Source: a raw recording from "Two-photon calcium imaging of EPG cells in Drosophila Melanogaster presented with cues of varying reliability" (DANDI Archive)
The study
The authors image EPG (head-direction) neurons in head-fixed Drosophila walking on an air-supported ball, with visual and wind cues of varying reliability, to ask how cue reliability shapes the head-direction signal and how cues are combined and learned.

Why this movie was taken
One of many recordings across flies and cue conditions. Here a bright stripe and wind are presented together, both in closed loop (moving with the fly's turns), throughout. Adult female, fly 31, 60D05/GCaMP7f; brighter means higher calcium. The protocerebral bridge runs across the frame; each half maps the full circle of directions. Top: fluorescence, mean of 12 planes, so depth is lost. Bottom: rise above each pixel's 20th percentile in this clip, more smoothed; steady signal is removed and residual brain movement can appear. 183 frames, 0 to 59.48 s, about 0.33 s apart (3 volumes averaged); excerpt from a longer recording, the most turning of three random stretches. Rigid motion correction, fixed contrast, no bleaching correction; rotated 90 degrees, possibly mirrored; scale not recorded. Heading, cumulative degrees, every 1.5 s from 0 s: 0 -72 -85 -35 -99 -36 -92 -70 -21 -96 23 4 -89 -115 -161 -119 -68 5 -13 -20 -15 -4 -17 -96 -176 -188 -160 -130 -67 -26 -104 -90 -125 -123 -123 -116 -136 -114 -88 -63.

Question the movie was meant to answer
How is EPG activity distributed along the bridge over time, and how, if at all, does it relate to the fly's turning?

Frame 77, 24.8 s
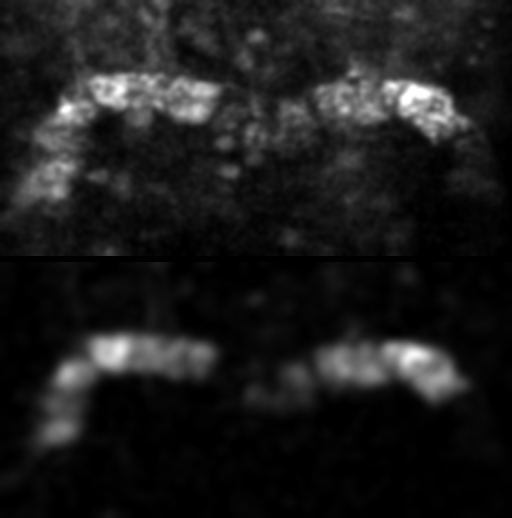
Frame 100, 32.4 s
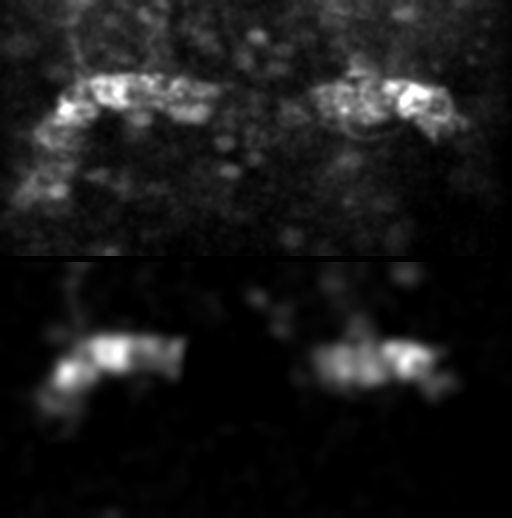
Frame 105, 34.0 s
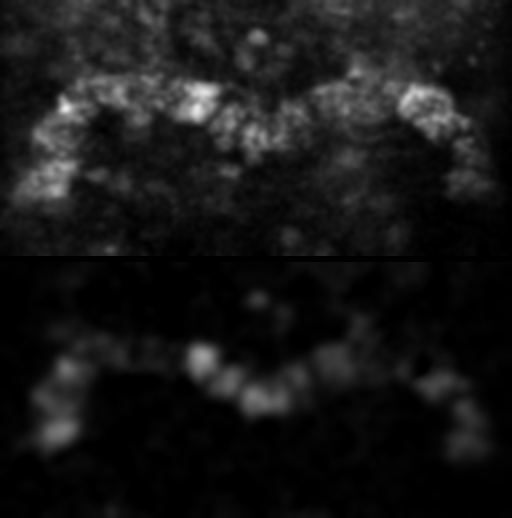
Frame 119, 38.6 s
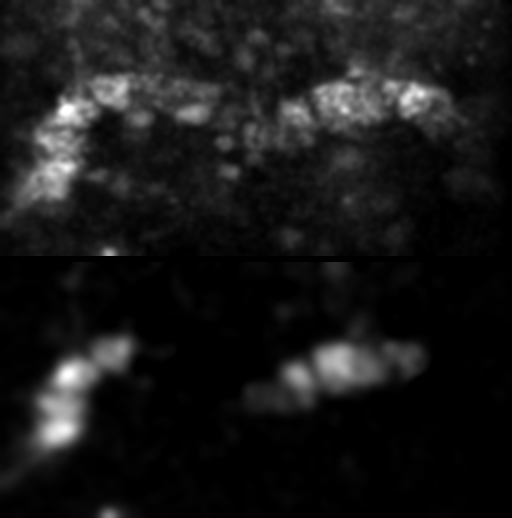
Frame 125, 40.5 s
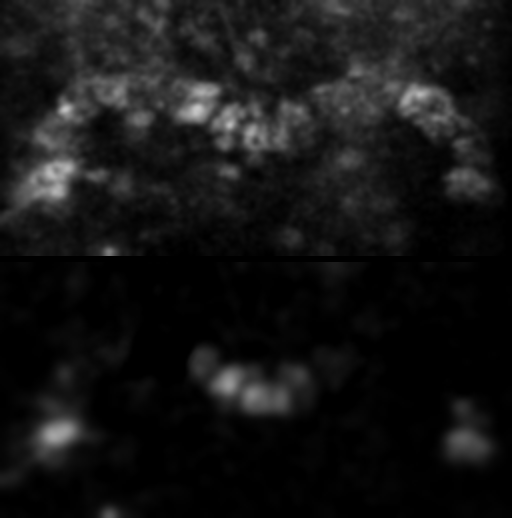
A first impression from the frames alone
The bump takes the complementary arc around the ring, against the sampled turn, yet lands where heading predicts. Sampled heading falls from -17 (33 s) to -96 (34.5 s), but EPG activity first steps laterally in the first half and toward the midline in the other, then lights glomeruli around the midline, with the usual route nearly dark at 33.7 s. By 34.6 s it matches patterns seen near -99. PEN input following the sampled turn should push the other way. Arriving correctly by the wrong route suggests the target was set by cue input through ring neurons, with the bump slipping a full cycle relative to self-motion. A fast unsampled turn could also do this.

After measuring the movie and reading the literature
Fly compass swings half-circle against the recorded turn
In one two-second event in one fly, the brain compass began moving the opposite way to the turn logged from the ball and ended about half a circle away; whether it truly slipped, or the fly made a fast spin that the coarse log missed, could not be tested.

This concerns one event in one fly. What would decide it - full-rate ball yaw, stripe and wind position, PEN activity - is not in the files, so neither cause nor mechanism was tested.

EPG neurons hold one bump of activity that appears in both halves of the protocerebral bridge. I folded both copies into one angle. In the first 33 s that angle falls when heading rises (r -0.95, slope -1.79), and 31 of 34 sampled steps above 10 degrees have the expected sign. At 33-34.5 s the listed heading falls by 79 degrees, so the angle should have risen.

It did not begin so. Over frames 101-103 both copies moved 32-49 degrees in the opposite sense, in 27 of 27 runs across settings and halves. That reversed onset is secure. The bump then broadened and re-formed on the other side of the ring, about 180 degrees from its start.

The route through frames 104-105 is less secure. Frame 104 is largely a mixture of earlier and later patterns, and the usual arc shows faint extra signal in frame 105. For the complementary arc, lateral-end glomeruli fill gradually, and a model with calcium decay prefers it at 5 of 5 decay settings. On time-compressed passages of known direction that model was right 8 of 8 by penalised loss and 7 of 8 by fit error, sometimes by tiny margins and mostly on shorter paths. I put the complementary arc at 70%.

The proposed mechanism, a cue-set target overriding PEN input, goes beyond this. Correct landing is weak evidence because the gain is not 1 and varies across the clip. If the arc is right, either the fly spun about +280 degrees and the listed heading lost a turn, or the compass slipped. The paper unwraps heading from 50 Hz tracking, which argues against a lost turn; how the listed values were unwrapped is not stated. A reversing unsampled turn leaves no winding difference.

Processing matters. Three-volume averaging can hide the sequence inside two frames, the excerpt was selected for turning, and heading is listed only every 1.5 s.

No clean repeat appears in 0 of 5 other movies; only two had rings good enough to judge. The nearest opened paper reports large EPG bump movements during small turns with PEN output blocked (PMC5440168). A spontaneous event in an intact fly is what remains new, if it is real.

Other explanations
1. Usual direction, too fast to resolve (about 30%). For: at the measured gain -79 deg predicts +141; the usual route over 33.3-34.8 s would be +231 (off by 90), the complementary route is -129 (off by 270); by 37.5 s usual-route winding is near the gain prediction; positive usual-route residuals in frame 105. Against: onset is the wrong way, complementary end fills early, decay model prefers the other sign.
2. Jump without traversal (overlaps the above). For: low vector strength and a good crossfade at 104. Against: progressive lateral filling.
3. Cue reset through ring neurons against PEN drive, as first proposed. For: landing residual +29 deg from the clip's mean offset. Against: no cue or PEN data; the gain is not 1, and that mean-offset fit is loose (accuracy 0.66), so landing is weak evidence.
4. Made by processing. Three-volume averaging plus calcium decay can blur a fast sweep into an apparent jump and hides the order of events inside 104-105. Averaging 12 planes loses depth but cannot easily move both bridge halves coherently. The excerpt was chosen for most turning, so fast, badly sampled turns are favoured. Listing heading every 1.5 s, or LOWESS smoothing, may create the mismatch. Brain motion or a splice is unlikely (<3%): correction at most 1.3 raw px, both halves agree, frame differences in the event (7.7, 7.5) are within the range elsewhere (up to 8.4).

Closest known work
Nearest: PMC5440168, Turner-Evans 2017 (opened, passages). Same: EPG bump making large movements during small turns, attributed speculatively to a low, destabilised bump. Differs: PEN output blocked. Left as new, if real: a spontaneous event in an intact fly with cues in closed loop and a possible lost cycle.
PMC12321575 (opened, passages): same data; in inverted gain the bump can follow the cue against the turn, but that is imposed.
PMC10060160, Ajabi 2023 (opened, passages): mouse HD resets rotate continuously through intermediate angles, fast ones with reduced network gain; imposed cue shift.
PMC8115876, Kim 2019: tried, not in the open collection.

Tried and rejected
Gain of 1 throughout: rejected for the first 33 s (1.79), while 15981978 fits 1.0 with R 0.94; in later stretches the slope is nearer 1 (-1.11, then -0.94 with r only -0.39), so the gain argument is not stable across the clip. Same-fly wind clip 15981938 does not show gain above 1 (0.63 on large steps). Crossfade as proof of a jump: rejected, a fast sweep can look alike. The 52-54 s episode as a second slip: about +185 deg over frames 160-166 with weak vector strength, sampled heading -20 of matching sign, then return; ambiguous. First arc test stopped on an empty region and was redone by angle bins. The first decay-model controls shared frames with the templates, so they were repeated without that overlap.

